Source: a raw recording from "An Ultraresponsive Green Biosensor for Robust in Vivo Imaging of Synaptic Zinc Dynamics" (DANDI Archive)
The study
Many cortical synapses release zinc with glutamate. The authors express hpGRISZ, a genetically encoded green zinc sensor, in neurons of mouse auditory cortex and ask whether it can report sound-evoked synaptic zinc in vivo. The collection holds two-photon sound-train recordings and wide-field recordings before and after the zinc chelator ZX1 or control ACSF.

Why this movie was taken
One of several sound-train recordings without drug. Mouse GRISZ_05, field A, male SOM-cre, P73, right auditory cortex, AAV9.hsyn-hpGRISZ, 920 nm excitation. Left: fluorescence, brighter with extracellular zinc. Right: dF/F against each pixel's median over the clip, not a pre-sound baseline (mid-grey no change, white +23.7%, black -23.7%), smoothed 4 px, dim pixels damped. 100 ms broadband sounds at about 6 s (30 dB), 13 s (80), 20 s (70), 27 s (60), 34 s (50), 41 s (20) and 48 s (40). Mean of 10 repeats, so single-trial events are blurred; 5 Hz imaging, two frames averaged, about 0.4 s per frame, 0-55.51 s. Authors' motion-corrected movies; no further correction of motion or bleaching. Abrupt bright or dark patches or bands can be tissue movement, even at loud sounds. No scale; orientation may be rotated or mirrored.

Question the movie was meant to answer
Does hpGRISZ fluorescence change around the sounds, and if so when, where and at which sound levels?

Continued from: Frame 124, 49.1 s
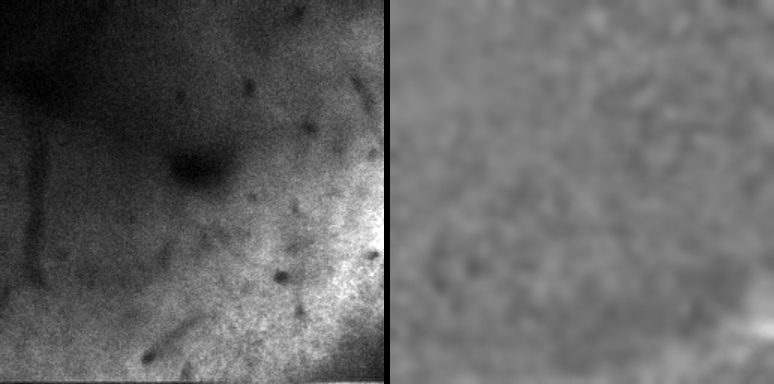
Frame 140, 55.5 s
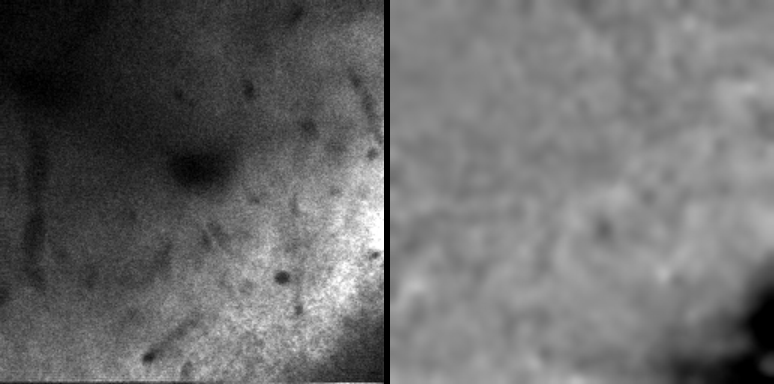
After the 40 dB movement the tissue shifts once more, then resumes a slow drift, and the cortex gives no zinc rise that can be separated from it. At 49.5 s, again about 1-1.5 s after the sound, the bright neuropil falls to about 3-4% below the median as the border excess grows slightly and the upper tissue shifts; both recover by 50.3 s. This weaker fall resembles the later movement after 50 dB. The border then darkens from 50.7 s and stays near the bottom of the scale through 55.5 s, while much of the bright neuropil climbs to about 2-3% above the median.

That broad, slow climb is what lingering zinc might look like, but much of it restores the level of 47-48 s, which was already 1-2% above the median with the border dark. The net gain is only about a percent, and the last-scanned neuropil does not join it, staying about 1% below. The anatomy shifts too: the small probable vessel has its dark spot on the corner-facing side, the reverse of the sound-evoked pair. A weaker reversed trace was present before the 40 dB sound, so the resting position has been drifting this way for longer. Sideways drift toward the corner should fill it, so a focus change is probably involved. Blood volume or a small zinc contribution remains possible.

Overall, movement after 40-80 dB masks the moments when brief zinc release would be expected, and the calmer 20 and 30 dB periods show no clear response.

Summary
Many cortical terminals load zinc into glutamate vesicles through ZnT3 and release both when they fire; hpGRISZ on neurons reports the extracellular zinc. Here the clearest sound-linked event is tissue movement. After 30 dB (6 s) the cortex shows no twitch, only baseline drift, a wavering border at the dark corner and a slow 5% dip with its low point at 10 s. After 80, 70, 60, 50 and 40 dB (first seen at 13.2, 20.4, 27.2, 34.3 and 48.7 s), labelled neuropil fills that corner, the adjoining bright neuropil dims by up to 10-17% and probable vessels blur or shift, so the mouse has probably startled or twitched. Most displacement reverses within one or two frames, except after 50 dB: there the tissue shifts again at 35.5 s and the neuropil stays broadly dim, recovering over about 3 s although vessels and border are largely back by 35.9 s. A weaker second fall follows 40 dB at 49.5 s. After 20 dB (41 s) the cortex is calm. Late in the clip (50.7-55.5 s) the border darkens and most bright neuropil rises to 2-3% above the median, only about a percent above its level before the 40 dB sound, while the vessels stay shifted; position probably explains much of it. Bleaching, blood volume and small zinc changes remain unseparated.

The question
Partly. Fluorescence does change in the first frame after 40-80 dB sounds, strongest at the dark corner and in the bright neuropil beside it. However, the neuropil mostly falls, and anatomy moves with it (13.2, 20.4, 27.2, 34.3, 48.7 s), so this is not evidence of zinc release. No graded relation of zinc to loudness can be read. After 30 dB (7.2 s) and 20 dB (41.5-43.9 s), with little movement, no clear rise appears; the neuropil creeps up by a percent or two around the 20 dB sound, but without a step and while the border darkens. Broad rises of many percent lasting seconds are unlikely after most sounds, but after 50 dB the long dip could hide one of several percent. Percent-level, local or sub-second signals could be missed throughout, especially with 0.4 s frames and damped dim pixels.

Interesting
1. Movement follows 40 dB but not clearly 20 or 30 dB, and a second field in the same mouse shows the same pattern. The 40 dB sound came last, so habituation alone does not explain the quiet responses. In other work, tones as soft as 50 dB make mice whisk, and sound-triggered whisking comes with a body twitch [PMC13326863]; orienting, arousal or startle could act here. Fairly sure of the pattern, unsure of the behaviour. Test with face and body video or neck EMG, randomized levels and single trials.

2. After 50 dB, and more weakly after 40 dB, the neuropil dims again at about 1-1.5 s. After 50 dB the vessel shift also returns, but the dimming outlasts it. A fast reflex may be followed by a slower arousal or body movement that changes focus, perhaps with vessel dilation. Low confidence: a few repeats could dominate the average. Test whether video-scored movements and vessel diameter predict it trial by trial.

3. In quiet periods the bright neuropil rises when the border darkens and falls when it brightens, as early as 3.2 and 5.2 s, before any sound. The vessel trace already points the other way before the 40 dB sound and does so more strongly at 55.5 s. Resting posture may set brain position and mimic slow zinc changes. Fairly sure that position contributes; zinc or blood volume may too. Test with a zinc-insensitive hpGRISZ mutant, a co-expressed red reference, fast z-stacks, and ZX1.

